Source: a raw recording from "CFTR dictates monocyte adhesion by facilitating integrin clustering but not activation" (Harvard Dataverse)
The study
The authors ask how CFTR, the channel mutated in cystic fibrosis, affects monocyte adhesion and the integrins involved. In this assay, monocytes (source not recorded; human blood monocytes elsewhere in the study) are perfused through a chamber that the paper describes as coated with P-selectin and ICAM-1.

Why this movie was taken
It is one of many recordings from three experiment days, with or without the chemokine CCL2 and with 0, 10 or 50 µM CFTR inhibitor, made to compare conditions. Here: 50 µM inhibitor (compound and timing not recorded), no CCL2 (inferred from labels), 15 September 2022. 'Rolling' in the file name is the assay, not a description of each cell. Greyscale is transmitted light with DIC-like relief; nothing is fluorescent, so integrins cannot be seen. Dark bands at top or bottom appear to be channel walls. Flow is right to left (inferred); shear stress and time since perfusion began are unknown. 200 frames, 0.3 s apart (every third raw frame), 0 to 59.7 s; about 0.97 µm per pixel (inferred). Fixed contrast, no registration or shading correction. Cell density differs between fields.

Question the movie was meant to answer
How do monocytes given CFTR inhibitor without CCL2 behave on the coated surface under flow?

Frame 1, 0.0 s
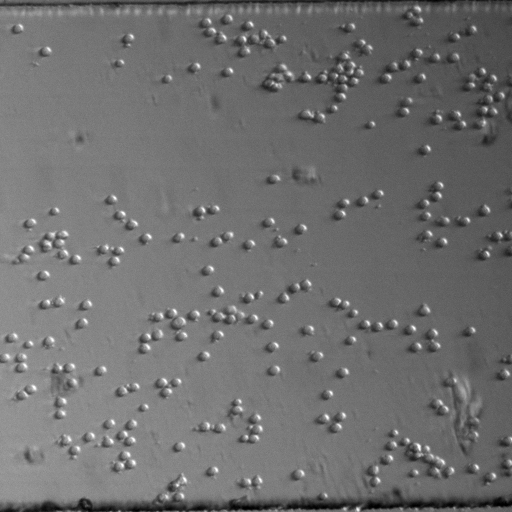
Monocytes are being perfused over an artificial vessel wall made of two endothelial proteins, P-selectin and ICAM-1. In other leukocyte work, PSGL-1 on microvilli forms fast, force-tolerant bonds with P-selectin, and as these break at the rear and form at the front, the cell rolls. The β2 integrins, chiefly LFA-1, bind ICAM-1 weakly when bent, but hold firmly once signalling recruits talin and kindlin to extend and open them. CCL2, acting through CCR2, normally provides that signal. Here it is absent, so the movie probes what selectin bonds and integrins without chemokine can do while CFTR, an anion channel previously linked to integrin-dependent monocyte adhesion, is inhibited. Integrins need not be idle: in neutrophils, P-selectin itself extends β2 integrins near engaged PSGL-1, and their grip on ICAM-1 slows rolling (PMC9692129).

Well over a hundred monocytes already sit at the surface, in sharp focus, as singles, chains and tight clusters. Nearly all are round, with no broad lamellae, so they have not spread; a few carry small knobs that could be protrusions, blebs or attached debris. The chains may reflect captured cells snagging followers through PSGL-1 and L-selectin, or simply local crowding. One frame cannot separate rolling from arrest, or specific adhesion from sticking, and without a control field, nothing here can yet be assigned to CFTR inhibition.

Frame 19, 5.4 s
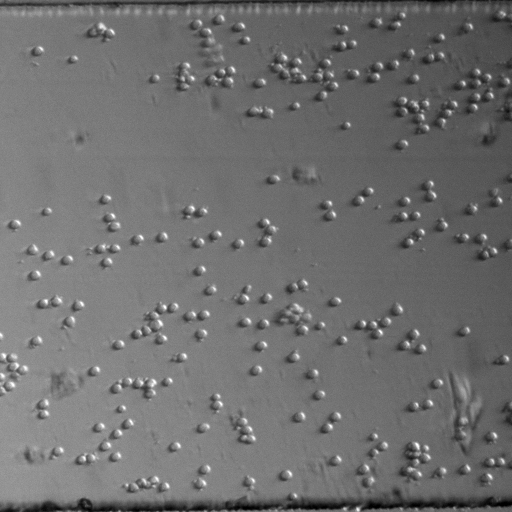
Most monocytes are rolling rather than arrested: nearly all have crept downstream while staying in focus at the surface. That is far slower than cells and clumps in the free stream, which appear or vanish within a second or smear. Typical singles average about 1–5 µm/s, with a median near 2 µm/s, a pace that fits PSGL-1 bonds to P-selectin turning over under load, perhaps with some integrin drag, although cell rotation cannot be resolved. The spread is wide: one cell beside a mid-channel surface mark and the compact core of a clump beside the surface scar have not moved, and a few others shifted only a few micrometres. Bond number, coating density or some LFA-1 grip on ICAM-1 could explain these.

Multicellular groups often travel faster, one small cluster near the upper wall at about 25 µm/s, probably because each surface contact carries more drag. One rolling group overtook and merged with slower cells, and a compact clump abruptly landed among rollers mid-field and was slowed. The initial chains were therefore mobile, reshaped by collisions. Inhibited cells evidently retain rolling, but CFTR's contribution needs controls.

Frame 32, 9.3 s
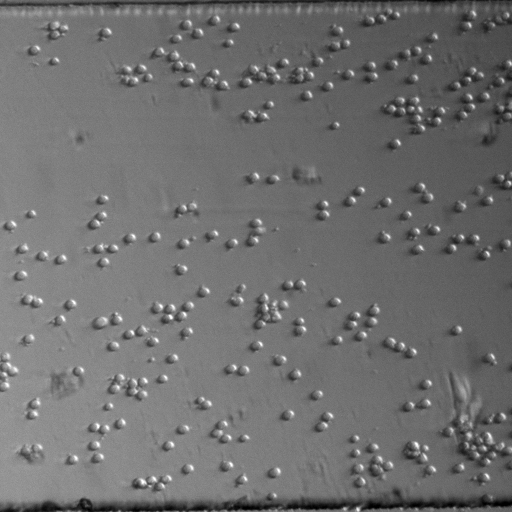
Short slips and fresh capture both feed the rolling population. A string of five monocytes near the upper wall was already at the surface at 5.1 s. At 5.4 s its lower three cells blurred, and by 5.7 s they had re-stopped about 15–20 µm downstream while the top two stayed put, so their tethers, probably PSGL-1 on P-selectin, failed and re-formed within about half a second. The mid-channel clump that had just landed has opened into a looser group, as its cells apparently gain their own surface contacts.

The immobile cell by the mid-channel mark still holds. By about 7.2 s a second monocyte appeared just downstream of it, then rolled away. This fits secondary capture, a brief L-selectin–PSGL-1 contact delivering the newcomer to the coating, but chance landing would look the same.

A raft of roughly twenty cells entered from upstream at about 15 µm/s and engulfed the cells at the surface scar. Several other cells barely moved, but all remain round, so firm integrin-mediated arrest is unproven.

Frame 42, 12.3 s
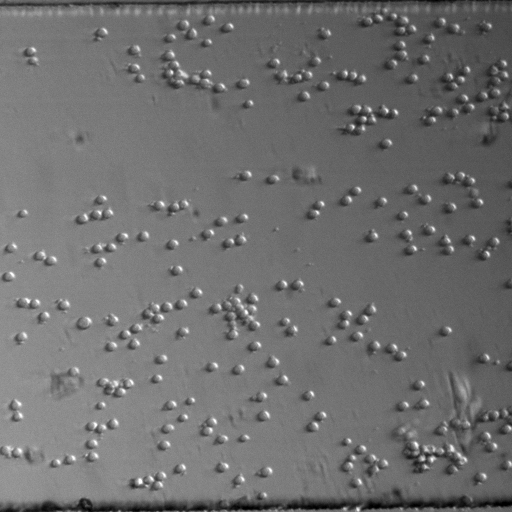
The rolling population is sorting itself by grip. Some single monocytes hold fast while neighbours a cell width or two away keep creeping: besides the cell by the mid-channel mark, one just above the central trio and one member of a pair near the scar did not measurably move in 3 s. This could be extra PSGL-1 bonds or LFA-1 binding to ICAM-1, but the cells stay round and may only be pausing.

Clusters bear more drag per bond and are less stable. The raft left the scar at roughly 20 µm/s and ran into a nearly stationary clump, which slowed its leading cells. A four-cell cluster near the upper wall crept at only a few µm/s until 10.8 s, then was gone from the field by 11.1 s, so its tethers probably failed abruptly rather than slipping gradually.

Capture continues: a newcomer settled immediately downstream of a rolling pair by 10.2 s, as in secondary capture. With CFTR inhibited, attachment and release evidently coexist, though inhibitor dependence remains untested here.

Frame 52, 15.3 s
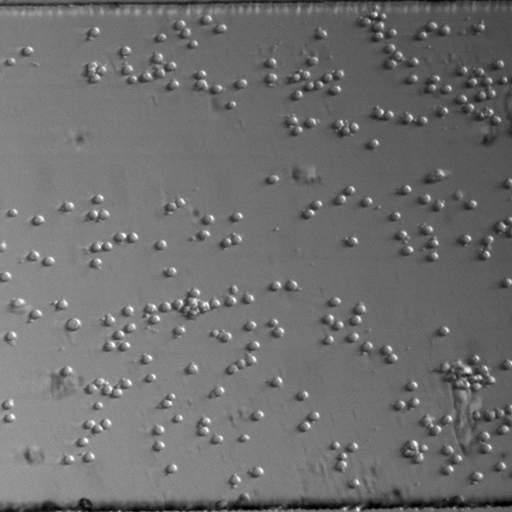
Clusters, not single monocytes, are now driving most of the exchange with the stream. A clump of about twenty cells entered after 12.9 s and its front reached the surface scar at roughly 100 µm/s, stalling there by 13.8 s while the rear piled up behind it by 14.4 s. Many new PSGL-1 tethers could brake it, but snagging on the scar is at least as likely, so this is not evidence of integrin arrest.

The earlier raft did the reverse: from 13.5 s its cells slid over the stationary clump they had run into, then shot downstream as a blurred stream by 14.4 s, leaving a remnant clump of about six cells that has scarcely moved since the start. Probably the piled-up cells lacked surface contact and peeled off together. The stream struck a group farther downstream and carried part of it away, so one release can trigger others. The mid-field cluster averaged about 25 µm/s until about 13.8 s, with one short hop near 40 µm/s, then dropped to about 10 µm/s as it joined a slower chain.

The monocyte by the mid-channel mark still holds, while its slow downstream neighbour vanished by 13.5 s, suggesting abrupt tether failure. Inhibited cells thus show both durable and fragile attachment, with most singles still creeping.

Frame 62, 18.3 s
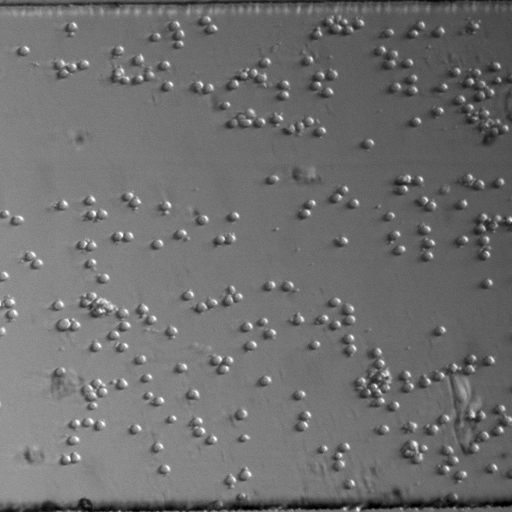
Clusters are moving in a stop-and-go cycle while most single monocytes keep creeping. The large clump left the scar within 0.6 s and advanced at roughly 70 µm/s, so its stall was temporary. It strung out single cells behind it, then slowed to about 30 µm/s as it met the slow rollers downstream. The shed cells probably had direct PSGL-1 contacts with P-selectin, while those riding on neighbours were carried on, which supports the earlier idea of uneven surface contact.

The mid-field cluster crept until about 16.5 s, broke loose at over 100 µm/s and was nearly stopped by 17.7 s among other slow cells. New tethers, collision or both could have braked it.

One newcomer passed through a group of slow monocytes, settled just downstream and slowed to their pace, consistent with secondary capture. The cell by the mid-channel mark and the small remnant clump near the scar still hold. Basal LFA-1 binding is possible there, but dense selectin bonds or nonspecific sticking would look alike.

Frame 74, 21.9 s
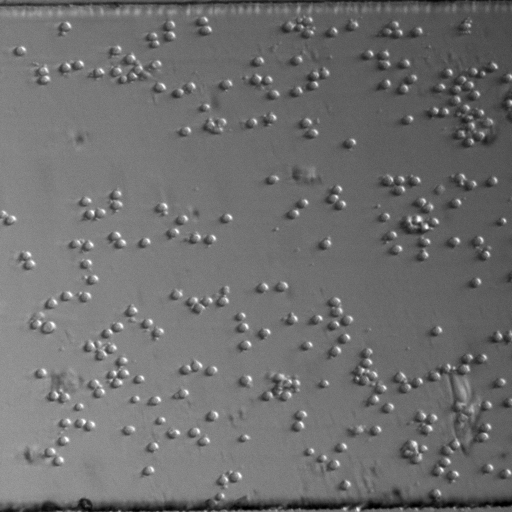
The clusters now show where adhesion is weakest: between the tethered cells and those riding on them. The large clump that left the scar crept at about 10 µm/s until 21.3 s, then split. Roughly a dozen cells jumped downstream at about 110 µm/s, still tightly packed, leaving a similar group almost in place. Presumably the retained cells had direct PSGL-1–P-selectin contacts, while the carried cells pulled away once drag exceeded their cell–cell links.

The former mid-field cluster repeated this: it slowed to 15–20 µm/s among slow rollers, then left the field after 21.3 s, shedding a short string of creeping cells. Conversely, a trio surged at about 40 µm/s, met a slow monocyte and unfolded into a row creeping at its pace, probably as each cell gained surface contact.

The mid-channel cell and remnant clump still hold. Inhibited monocytes therefore sustain attachment at some sites, but without spreading or controls its integrin dependence is unknown.

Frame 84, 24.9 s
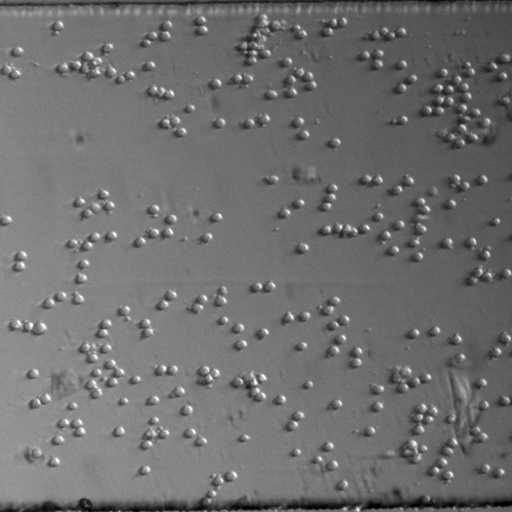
Cells regain braking as compact clusters flatten onto the coating. The tight clump left upstream of mid-field jumped downstream between 22.2 and 22.8 s at about 75 µm/s, slowed to 10–20 µm/s by 23.4 s and opened into a row. Likely each cell then had its own PSGL-1 contacts, although contact with neighbours could also have helped. Similarly, the spread-out upper-channel group of some two dozen cells advanced at only about 4 µm/s, like single rollers, so grouping alone does not weaken adhesion; stacking may.

Near the upper wall, a blurred clump arrived by 22.5 s, ran into slow cells and swept on with them at roughly 50 µm/s, stretching across the flow. Several cells also tore from a lower chain at about 22.8 s, leaving a pair creeping; some possibly re-tethered downstream.

The mid-channel cell and remnant clump still hold, but round shape cannot distinguish LFA-1 from strong selectin attachment.

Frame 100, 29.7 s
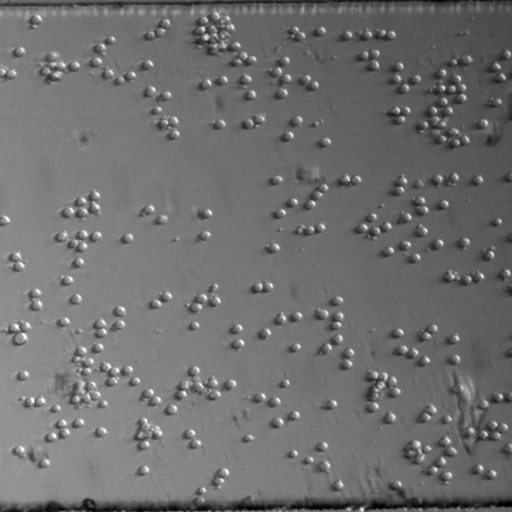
Collisions now brake, strip and stack clusters, while most singles keep creeping. The group near the upper wall ran into a slow pair by about 27 s. Its front nearly stalled, but its string of trailing cells kept coming, so by 29.7 s about twenty cells had packed into a compact mound. Slow tethered monocytes can therefore act as a barrier, and braking does not always flatten a cluster as it did earlier.

At mid-channel, a small clump blurred among slow cells at 26.4 s, advanced at over 100 µm/s, slowed against a chain, then vanished downstream after 28.8 s. The chain stayed behind, as expected if only its cells had firm P-selectin contacts. Lower down, a second clump split; the freed part paused among slow cells, then resumed at about 100 µm/s.

The mid-channel cell and remnant clump moved only with the whole field, channel walls included, which jumped about 4 µm upstream at 25.5 s, so both still hold. This remains compatible with LFA-1 or selectin bonds.

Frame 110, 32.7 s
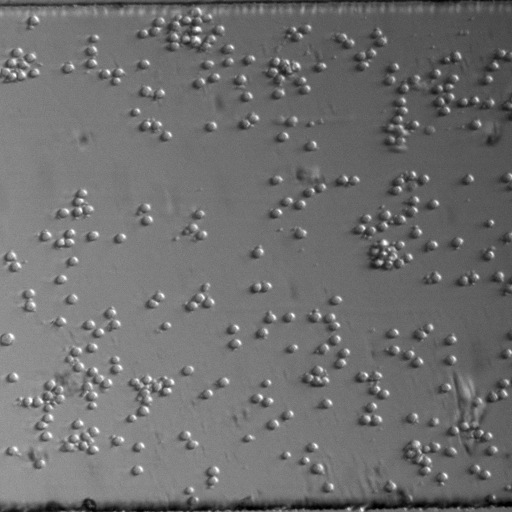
Braking and flattening are separate steps. The mound near the upper wall crept at roughly 8 µm/s and began to open into a looser sheet, so the flattening missing from the last note was delayed there. Its stacked cells probably settled and formed their own PSGL-1–P-selectin contacts. By contrast, a compact clump of about fifteen cells appeared near the upstream edge at 30.6 s, advanced at about 40 µm/s on average and caught up with slow monocytes by 32.1 s, yet was still a tight pile at 32.7 s.

Slow cells again acted as a brake. In the dense upper group, the lower part surged at about 90 µm/s until 30.3 s, stalled behind a slow trio, then drew out into a column across the flow while its neighbours crept. Another arriving clump fell from about 130 to 35 µm/s among slow cells. Lower down, about five cells broke from a cluster, leaving a chain.

The mid-channel cell and remnant clump still hold without spreading, so LFA-1 engagement remains unproven.

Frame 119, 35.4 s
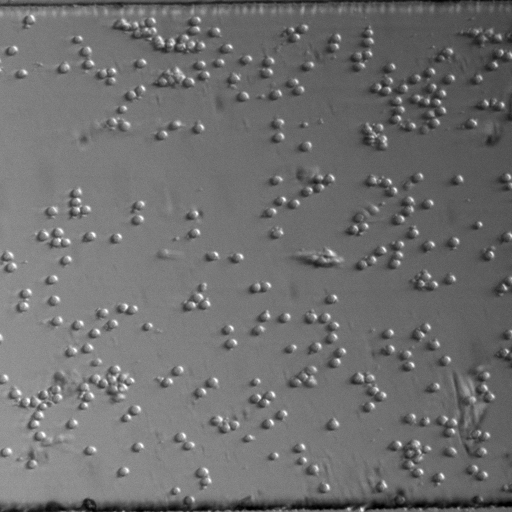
Partial flattening does not guarantee lasting attachment. The tight clump that had caught up with slow monocytes drew out along the flow by 33.6 s and slowed from over 20 to about 10 µm/s. Between 35.1 and 35.4 s its leading part tore away as a blurred pile, leaving a sparse row of slow cells. Probably only some clump cells had gained PSGL-1–P-selectin contacts, and cells still riding on others pulled loose together.

Near the upper wall, the sheet split into two strings after about 34.5 s, the outer running ahead. Another clump just below crossed at roughly 40 µm/s on average, with a faster run near 85 µm/s at about 34.8 s, yet ended compact, so passing slow cells need not stop or unpack one.

A fast newcomer appeared beside a mid-channel single at about 34.5 s and settled just downstream, consistent with secondary capture or chance landing.

The mid-channel cell and remnant clump still hold, round and unspread. Inhibited monocytes retain capture and rolling, but the basis of these holds stays unresolved.

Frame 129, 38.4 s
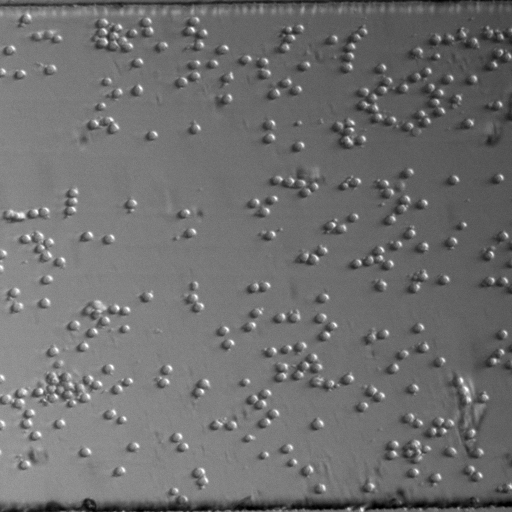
Detached monocytes are quickly re-tethering, so a broken bond often costs a short hop rather than loss from the surface. At about 37.5 s one cell left a pair on the upstream side, blurred past a slow single and settled just downstream of it by 37.8 s. Another apparently came off a nearby cluster and slowed to about 20 µm/s. PSGL-1 rebinding P-selectin, perhaps helped by neighbour contact, could explain both.

Clusters did this less reliably. The tight upper clump shot downstream at about 230 µm/s between 35.7 and 36.3 s, leaving two cells, then braked to about 50 µm/s among slow cells before exiting. A blurred mid-channel pile landed by 36.0 s and crept briefly, but most of it left by 37.5 s; a trio stayed. A third clump loosened at about 16 µm/s, and lower down a cluster packed against slow cells into a raft.

The remnant clump near the scar still holds without spreading. Tethering thus remains renewable with inhibitor present, though its CFTR dependence is untested here.

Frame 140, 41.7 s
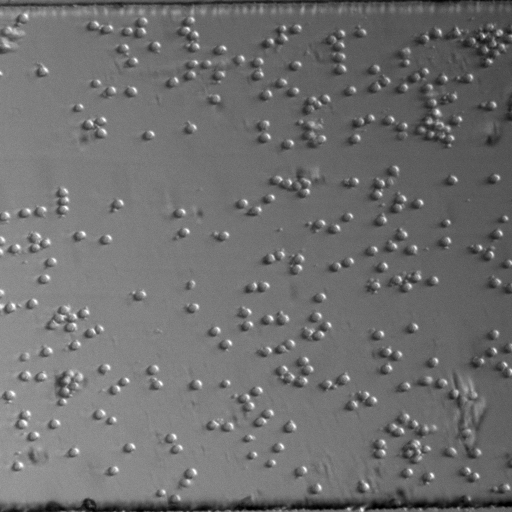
Slow, tethered monocytes keep halting loose groups, but the halts fail easily. In the upper channel, the downstream arm of a ring of cells broke away at roughly 30 µm/s, ran into a slow cluster and packed with it into a column across the flow by 40.2 s. It crept until about 41.1 s, then sped up again and split as its middle blurred, probably because stacked cells lacked their own PSGL-1–P-selectin contacts. A clump of about fifteen newcomers then reached slow cells just upstream.

The raft lower down broke up: most of its cells moved on downstream, leaving a compact pile of about ten. By contrast, a trio lined up across the flow stayed intact, creeping at about 2–3 µm/s, as expected if each member rolls on its own bonds.

The remnant clump, a mid-channel pair and some scar cells scarcely moved. All remain round, so longer-lived selectin bonds, basal LFA-1 or nonspecific sticking remain possible.

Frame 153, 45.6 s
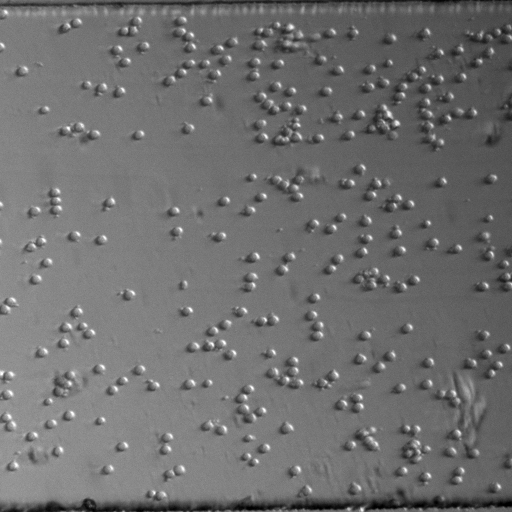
Surface grip in these groups is not set by stacking alone. A blurred pile in the upper channel came into focus by 42.3 s, then crept at only about 4 µm/s for 3 s while still compact. Its lowest cells probably carried enough PSGL-1–P-selectin bonds to hold the rest, though nearby slow cells may have helped. This qualifies the earlier suggestion that stacking weakens adhesion.

Just upstream, a compact clump slid out of a larger group at about 15 µm/s, leaving a column of monocytes creeping at about 5 µm/s, which again suggests that surface contact is shared unevenly. Between these levels of grip, several cells from a small group hopped downstream by 43.8 s, joined slow cells as an arc and barely moved afterwards.

Near the upper wall, incoming cells strung out; by 45.0 s a clump had piled onto slow cells farther downstream. At the mid-channel mark, a small newcomer slid over the holding cell between 43.2 and 44.4 s without dislodging it.

The remnant clump beside the scar still holds, and the lined-up trio creeps at about 2 µm/s. All remain unspread, so LFA-1's contribution is still unresolved.

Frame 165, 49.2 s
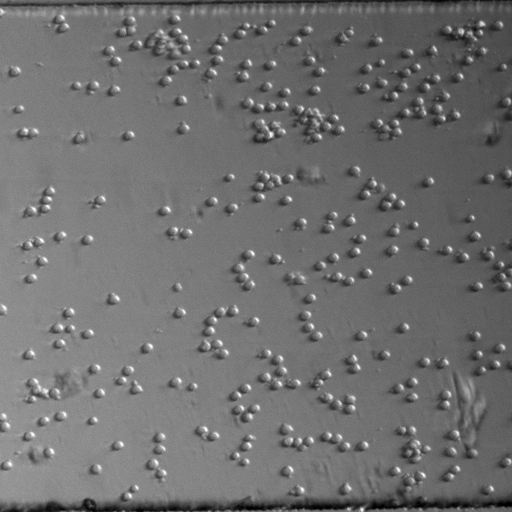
Attachment of the clusters is repeatedly lost and regained, whereas singles creep on. The compact clump that had slid out of a larger upper-channel group moved at about 15 µm/s, blurred at 47.4 s, jumped at roughly 60–75 µm/s and by 48.3 s had nearly stopped just behind the slower pile, which itself crept on at about 6 µm/s without breaking up. The jumper's bonds, probably PSGL-1 on P-selectin, were therefore temporary, while the neighbouring pile's were more durable. A clump near the upper wall likewise alternated fast runs and pauses. Contact with slow cells, new selectin tethers or denser coating could each explain the braking.

Just upstream, the lower end of a cell column pulled away by 47.4 s and stalled in a small group creeping at about 4 µm/s. Two clusters lower down unpacked: one left a string of slow cells behind a departing blurred pair, the other opened into a row reaching a slow single.

The trio creeps but now slants, as if each member rolls independently. The cell by the mid-channel mark was crowded at 47–49 s, but one cell apparently stayed there as the group slid past. The remnant clump still holds unspread, so LFA-1 involvement remains unproven.

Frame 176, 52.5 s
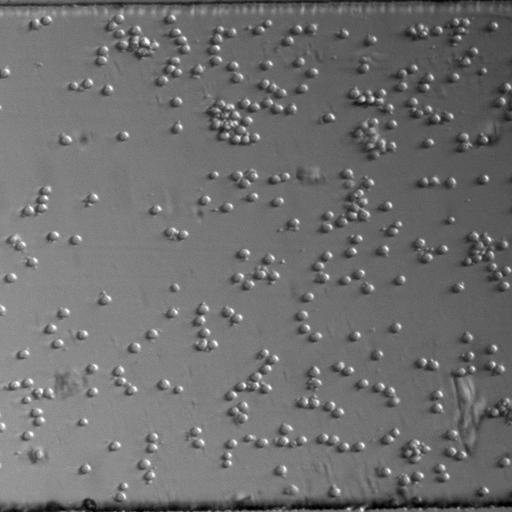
Slow, tethered groups are acting as landing sites for faster clusters, but they only partly brake them. A raft of about a dozen cells entered the upper channel by 50.4 s and ran at about 70 µm/s into a group creeping at only a few µm/s. The pile then moved at roughly 25 µm/s, so the arrivals slowed while the slow cells were pushed or dragged faster, as if their existing PSGL-1–P-selectin bonds now shared more load. The raft also shed three cells near an upstream surface mark, and these soon all but stopped; local coating or the mark itself could explain that.

A blurred clump hopped at about 200 µm/s onto another slow group between 51.3 and 51.9 s, forming a column across the flow. Farther downstream, a compact pile caught up with its neighbours and fused into about twenty cells.

The departing blurred pair was not lost: it probably halted among slow cells by 50.4 s. The remnant clump still holds, and the trio creeps at about 2 µm/s. All remain round, so LFA-1 engagement is still unproven.

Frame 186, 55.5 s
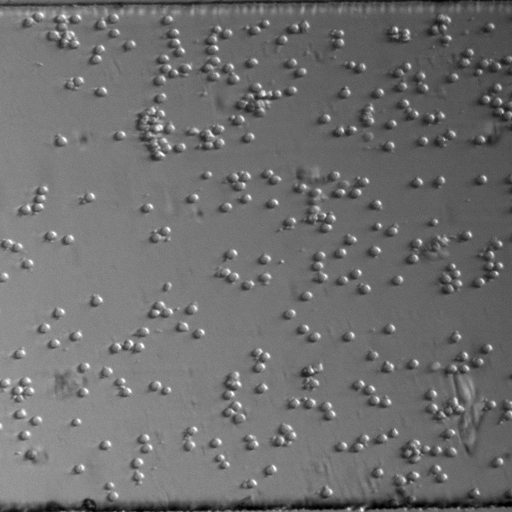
Slow retained cells are working as relay stations, catching a moving cluster briefly and then losing part of it. The large upper-channel pile split by 53.4 s, its front pulling ahead while a tail stayed. A clump behind it then apparently jumped at roughly 350 µm/s onto that tail by 54.0 s, leaving about three cells behind. Most of the added mass slid on to the leading part by 54.6 s, forming a dense column that then barely moved, while about seven cells lagged. Riders probably lacked their own PSGL-1–P-selectin contacts, and the column may have shared load with cells beneath.

Just upstream, a smaller clump hit a row of slow rollers at about 100 µm/s, held for nearly a second, then slipped about 60 µm farther. Another clump crossed the scar and opened beyond it, so the scar need not trap cells.

The remnant clump still holds, and many singles creep at a few µm/s. Without spreading, LFA-1's contribution remains unproven.

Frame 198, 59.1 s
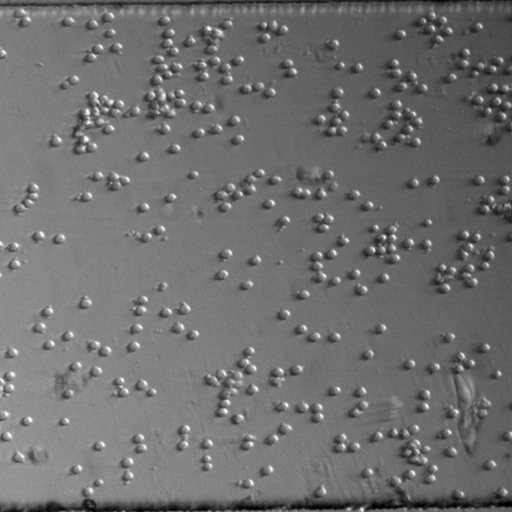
Attachment of the clusters is still renewable but short-lived at the end of the recording. The dense column's hold failed: its seven laggards caught up by 56.7 s, then the combined mass slid downstream at roughly 65 µm/s, split, and nearly stopped again by 57.9 s, when the rear began closing on the front. Added drag from the arrivals may have overloaded its PSGL-1–P-selectin bonds.

The clump behind it hopped at about 80 µm/s after 56.1 s, leaving a few slow cells, and reached the end of a slow string. There it opened into about a dozen cells creeping below 10 µm/s, so flattening, neighbour contact or both could have restored grip. A small cluster apparently made a similar hop and slowed to a few µm/s, whereas another blurred away beside the scar at 59.1 s, leaving a pair.

Singles creep at about 1–5 µm/s and the remnant clump holds, all unspread. Inhibited monocytes thus retain capture and slow rolling, but the movie alone cannot assign the scarcity of clear arrest to CFTR inhibition, since CCL2 was also absent.

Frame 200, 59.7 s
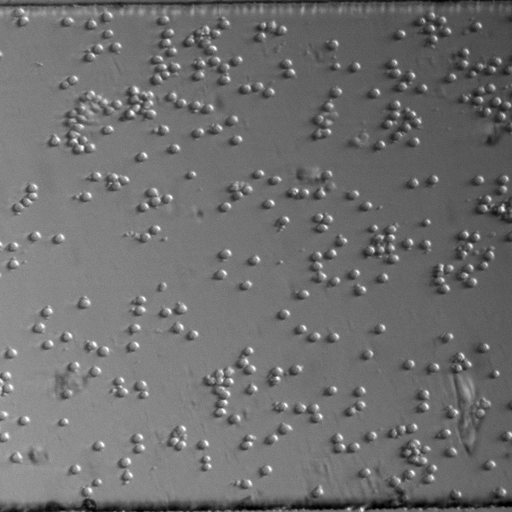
Monocytes are still detaching and re-tethering within a fraction of a second as the recording ends. At mid-channel, two cells apparently broke from a slow cluster, crossed roughly 120 µm by 59.4 s as a blur beside a pair of slow singles, and were in focus between them by 59.7 s. New PSGL-1–P-selectin tethers probably caught them, helped by contact with the tethered cells. Lower down, a few blurred newcomers landed on a slow pair and formed a compact clump.

In the upper channel, the rear group slid at about 35 µm/s until it met the tail of the front group, leaving a row of slow cells behind. The front bowed downstream as its middle blurred, probably because stacked cells there lacked their own surface bonds.

Most singles barely advanced, and the remnant clump still holds unspread. Inhibited monocytes thus keep selectin-like capture and rolling without clear arrest, but only matched untreated and CCL2-stimulated fields could show what CFTR contributes.

